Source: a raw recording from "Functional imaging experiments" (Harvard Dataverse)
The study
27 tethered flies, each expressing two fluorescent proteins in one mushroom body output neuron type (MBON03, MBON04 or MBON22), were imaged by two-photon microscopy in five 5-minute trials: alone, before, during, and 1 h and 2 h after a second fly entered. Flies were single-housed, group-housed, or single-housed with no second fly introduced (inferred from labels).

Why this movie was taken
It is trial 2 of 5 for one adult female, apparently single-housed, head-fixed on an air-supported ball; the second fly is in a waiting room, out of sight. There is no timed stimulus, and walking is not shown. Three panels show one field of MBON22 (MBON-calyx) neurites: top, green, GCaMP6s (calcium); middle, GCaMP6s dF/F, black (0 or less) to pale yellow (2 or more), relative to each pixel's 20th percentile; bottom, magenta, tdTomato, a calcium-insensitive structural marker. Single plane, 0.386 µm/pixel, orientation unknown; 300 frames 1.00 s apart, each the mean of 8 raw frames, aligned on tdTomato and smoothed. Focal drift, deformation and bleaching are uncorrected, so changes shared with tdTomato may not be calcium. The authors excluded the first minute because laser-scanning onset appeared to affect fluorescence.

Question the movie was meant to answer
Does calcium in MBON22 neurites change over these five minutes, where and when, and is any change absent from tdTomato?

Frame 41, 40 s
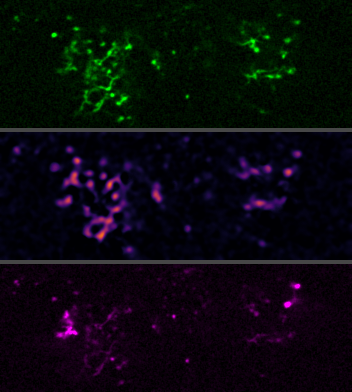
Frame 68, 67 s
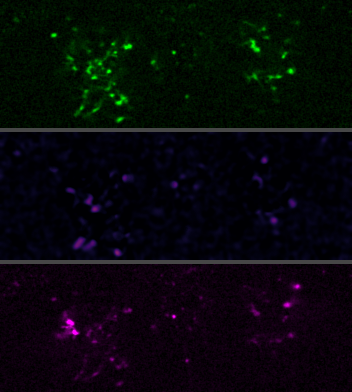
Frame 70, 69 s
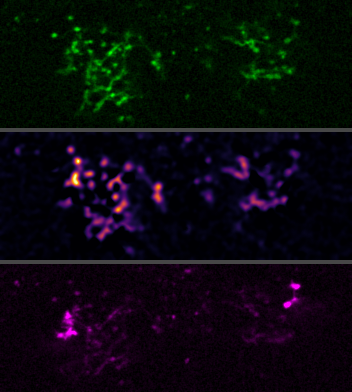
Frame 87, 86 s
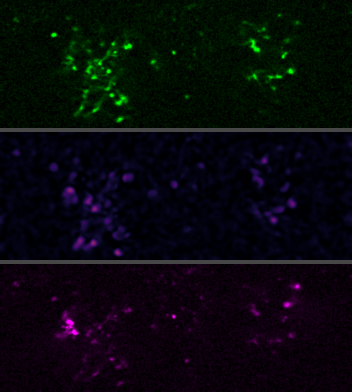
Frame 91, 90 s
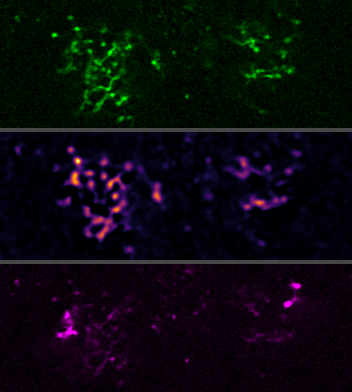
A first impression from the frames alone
Two distant tdTomato-rich structures share slow calcium changes that the mesh between them does not show. Seen: the paired swellings and the outer part of the cluster are bright in GCaMP6s dF/F near 25, 103, 190-197 and 214 s and weak near 34, 90, 113 and 171 s, although the mesh is well in view at several of the weak times. The notes give a correlation of about 0.9 after tdTomato depth correction in each of this fly's five trials, and a mesh residual of only about 5%. Both structures lie on the outer flank of their group, roughly as mirror images. Inference: they may be matching left and right compartments driven by shared input, branches of one cell that differ from its fine neurites, or a different cell type labelled by the driver. Each option would change what a whole-field MBON22 trace means. A tilt common to both sides is still possible.

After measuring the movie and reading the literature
Mirror-image neurites share a separate calcium signal
In all five recordings of one fly, two structures on opposite sides of the imaged field rise and fall together in calcium over seconds to tens of seconds while the fine neurites between them change far less, which suggests (but does not prove) that the recording contains a second kind of neurite.

Untested first: no cell body was traced, no second fly was available and only one plane was imaged. What follows is one pair of structures in one fly.

MBON22 sends terminals to both sides of the brain. The field holds two groups of fine green neurites. On the outer flank of each sits a different-looking object, a cluster on one side and joined swellings on the other, bright in the structural marker.

Their shared signal is real in 5 of 5 trials. Focus jumps often, and thin tufts brighten in both channels together (r 0.98-0.99), but the cluster's green is unrelated to its red (r 0.03). Its green/red ratio tracks that of the swellings across the field: 0.81-0.94 by trial after removing focus, time and mesh (largest nulls 0.17-0.25), 0.89-0.95 between frames matched for focus (largest nulls 0.43-0.55), and 0.91-0.95 after a held-out focus model. All 20 pairings of different trials fail.

Several results cut the other way. In this movie, focus and time predict about half of the cluster's variation and a third of the swellings'. The mesh is not silent: without the mesh as a regressor it shares a weak component above null in 3 of 5 trials. The time 34 s is intermediate, not weak. The rhythm is irregular, with typical runs of seconds and occasional ones of 17-43 s. Still, the structures change about two-fold and the mesh about 13% here.

What are they? Their green/red ratio is six- to twelve-fold below the mesh's. Pooled over trials, 13 of 34 other low-ratio spots in the groups follow them, against 0 of 376 high-ratio spots and 0 of 74 low-ratio midline or edge spots. But none of the 13 is in this movie or the first trial, and a strand leading from the cluster into the mesh did not carry the signal at its midpoint. I infer a second labelled process or cell type with shared drive (about 60%). MBON22's own branches remain possible (about 23%), helped by the weak mesh component. Neither cause nor identity was tested.

Registration, smoothing and frame averaging act on both channels alike, so they are unlikely to create a green-only change in two distant objects; raw files were not checked. The structures are 5-9.5% of field green, so a whole-field average would change modestly.

The record does not mention this, and the source paper was not found. The nearest opened paper reports symmetric odor-evoked signals in larval modulatory neurons. What is left as new is spontaneous, mirrored co-variation of two red-rich structures within an adult MBON22 recording.

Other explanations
1) Branches of MBON22 itself, differing from its fine neurites. About 0.23. For: MBON-calyx terminals are bilateral. The mesh shares a small component: without the mesh regressor A-left mesh is 0.30, 0.21, 0.46, 0.09, 0.46 by trial (largest nulls 0.26, 0.27, 0.23, 0.26, 0.31), so above null in 3 of 5; focus-matched 0.41, 0.51, -0.02, 0.00, 0.57. Against: the tenfold ratio and fivefold amplitude differences between adjacent neurites, and no mesh relation at 1 h. Haze from A/B or a weak shared drive could also give the mesh component.
2) Common tilt, depth or motion. About 0.05. For: focus and time predict R2 0.53 (A) and 0.30 (B) held out in this movie. Against: that R2 is -0.38 to 0.26 in the other four trials, while the residual A-B correlation is 0.91-0.95 in all five; LT is at or below its null without the mesh regressor in 5 of 5.
3) Bleed-through, saturation, laser or detector fluctuation. About 0.03. Against: unsaturated pixels; 0 of 74 low-ratio midline or edge spots follow.
4) Leakage from mesh. About 0.02. Against: mesh varies much less; 0 of 376 high-ratio spots follow.
5) A mixture, or A/B being MBON22 and the mesh the other cell. About 0.07.

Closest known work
Nearest opened: PMC12889419 (passages). Same: modulatory mushroom body neurons give left-right symmetric calcium signals. Differs: larva, odor-evoked. Left as new: spontaneous mirrored co-variation of two red-rich structures inside an adult field recorded as MBON22, distinct from its mesh.
PMC4273437 (passages opened). Same: MBON-calyx (MB-CP1) terminals are bilateral in the crepine; split-GAL4 patterns vary with reporter and can include off-target cells. Differs: anatomy only, and the driver of this dataset is not known.
PMC7541083 (passages opened). Same: calcium can be local within one neuron. Differs: APL, evoked activity, no mirrored synchrony.
PMC7909955 (passages opened): names MBON22; no matching physiology in the passages returned.
PMC11778931 (passages opened): driver lines and variable projections; no MBON22 imaging in the passages read.
PMC10945696 (opened): no match for MBON22.
Spontaneous synchronous dopamine-neuron activity is a remembered lead only; a check did not return it.

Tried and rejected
DF/F colours as evidence: rejected, since focus jumps dominate the tufts. Whole-ROI ratios: replaced by unsaturated pixels. 'The mesh does not show it': narrowed to 'shows it far less', because the first test had used left-mesh ratio as a regressor; removing it reveals a weak mesh component above null in 3 of 5 trials. A low-ratio second arbor in this movie: not supported, 0 of 3 spots. Tracing a strand into the mesh: inconclusive. A fixed rhythm: not supported. Large contamination of a whole-field average: modest at most, A+B are 5.0-9.5% of field green. 
Could processing produce it? Registration on tdTomato may steady the red-bright structures and smoothing mixes neighbours, but both act alike on the two channels and should affect other spots. Averaging 8 raw frames can blur motion but not create a green-only change shared by two distant objects. Fixed-contrast clipping was avoided. Raw files were not available, so this is argued, not tested on raw data.

